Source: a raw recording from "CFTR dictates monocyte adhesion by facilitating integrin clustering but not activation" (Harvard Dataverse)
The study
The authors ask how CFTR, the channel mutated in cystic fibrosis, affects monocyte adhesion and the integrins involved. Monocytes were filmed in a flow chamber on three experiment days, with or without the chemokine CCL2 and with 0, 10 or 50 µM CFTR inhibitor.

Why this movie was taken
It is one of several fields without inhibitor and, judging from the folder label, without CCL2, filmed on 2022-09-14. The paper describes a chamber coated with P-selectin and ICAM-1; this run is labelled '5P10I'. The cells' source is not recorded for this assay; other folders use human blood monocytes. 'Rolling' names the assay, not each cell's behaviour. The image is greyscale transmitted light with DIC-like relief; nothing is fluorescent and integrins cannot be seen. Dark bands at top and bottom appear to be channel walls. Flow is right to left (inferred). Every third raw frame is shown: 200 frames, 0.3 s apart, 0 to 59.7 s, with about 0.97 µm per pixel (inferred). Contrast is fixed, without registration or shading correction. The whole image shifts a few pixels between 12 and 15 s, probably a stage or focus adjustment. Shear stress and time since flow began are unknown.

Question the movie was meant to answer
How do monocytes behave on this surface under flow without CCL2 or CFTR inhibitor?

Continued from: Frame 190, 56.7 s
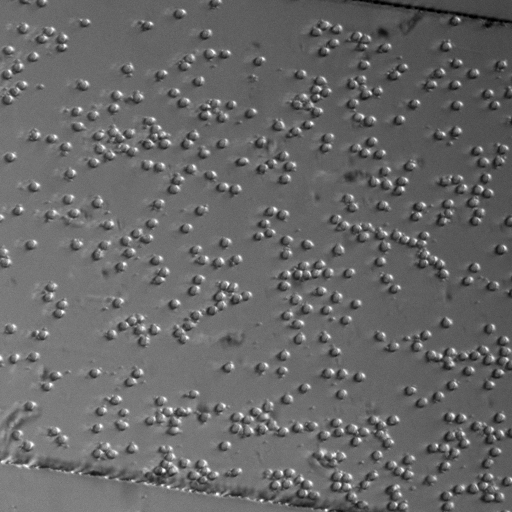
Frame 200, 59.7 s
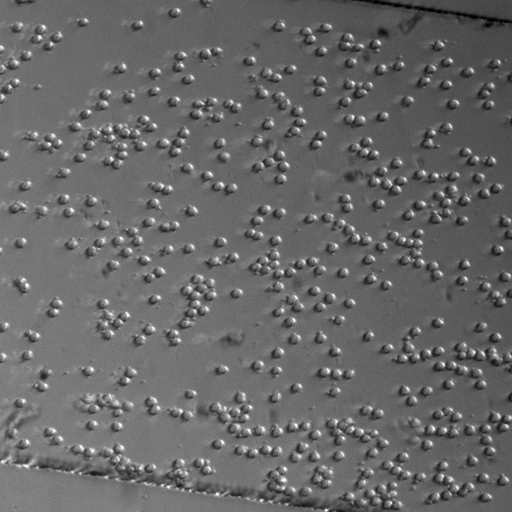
The floor continues to release and re-catch monocytes to the end of the movie, with no progression toward general arrest. In the lower half, the upstream cells of a diagonal group pile up and blur at 58.2 s, probably riding over their neighbours, then open by 58.8 s into a mostly single-layer patch roughly 20 µm downstream. Their trailing companion creeps on alone at about 3 µm/s. Near the lower wall, a small pile breaks loose, leaves a motion streak at 57.3 s, and lies as a slow file by 58.2 s, roughly 75 µm away. New P-selectin contacts probably brake both. Another pile is still surging ahead at 59.7 s.

The upstream pair has stayed within about 1 µm for the whole minute, as has the lone cell in the lower half. Most isolated cells creep at about 1–4 µm/s, as at the start, and are still round. Without CCL2 or inhibitor, this surface therefore supports mainly transient, selectin-like braking plus a small held minority. Whether basal integrin activity contributes cannot be told without blocking it.

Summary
Monocytes on this floor stay near it through adhesions that mostly slow them without stopping them. From the first seconds to the last, isolated cells crept downstream at a median of about 2 µm/s, most between 1 and 4, at different speeds and with sudden slips, such as about 20 µm within 0.3 s ending at 5.7 s. Selectin bonds that break and re-form quickly, known from other leukocyte assays, would produce this motion; rotation and bonds were not resolved here.

Clumps followed a cycle. Cells piled up, lurched forward at tens to over 100 µm/s, met slower cells or the floor, and opened into single layers (14–16, 32–34, 38–40 and 57–59 s). Stacked cells probably carry more drag per floor contact, and flattening restores contacts. Cell–cell bonds were weak, since groups repeatedly split. A small minority held fast: at least four of several hundred cells, including a pair, kept their places for the whole minute. By 59.7 s the field held somewhat more cells than at the start, still round and unspread.

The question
Without CCL2 or CFTR inhibitor, monocytes mainly show slow, intermittent, rolling-like travel, with frequent release and recapture, few firm holds and no visible trend toward arrest or spreading. The movie answers this clearly for behaviour: displacements over 0–4.2 s and 56.7–59.7 s show the same creeping, 5.4–6.9 s shows a single-cell slip and braking, and 0–59.7 s shows the held pair. A second field of the same condition gave the same median speed.

It answers only partly for mechanism. Rolling versus sliding, P-selectin dependence and basal integrin activity cannot be separated, and the shear is unknown. A field with CCL2 plus 10 µM inhibitor had about half its isolated cells stationary over 3 s, against about 2% here, but it differs in two factors and includes cells already stuck out of focus. The effect of CCL2 or CFTR cannot be read from these fields alone.

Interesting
1. Clumps outran single cells, then unfolded when slowed. Crowding may therefore control adhesion through drag and floor contact as well as receptors. I am confident of the pattern, less of the cause. Vary cell density and P-selectin density at known shear, and block L-selectin or PSGL-1 to test cell–cell capture.

2. Some cells stayed within about 1 µm for the whole minute while neighbours slid past. They could be a subset with partly active integrins, cells with many selectin bonds, or nonspecific sticking. In other work, neutrophils adhered firmly to P-selectin without chemokine (PMC5291781), and ICAM-1 slowed the P-selectin rolling of treated HL60 cells (PMC10164934), so both receptors are plausible. The hold is clear; its cause is open. Compare β2-integrin blockade, floors lacking ICAM-1, and uncoated floors.

3. Small bodies sat on some cells. One stayed on the floor when monocytes beside it left, by 32.7 s and again by 39.3 s, and a third cell later slid past it. If they are platelets, they might add bonds or bridge cells; debris is equally possible, so confidence is low. Label CD41 with a monocyte marker, and repeat after platelet depletion.

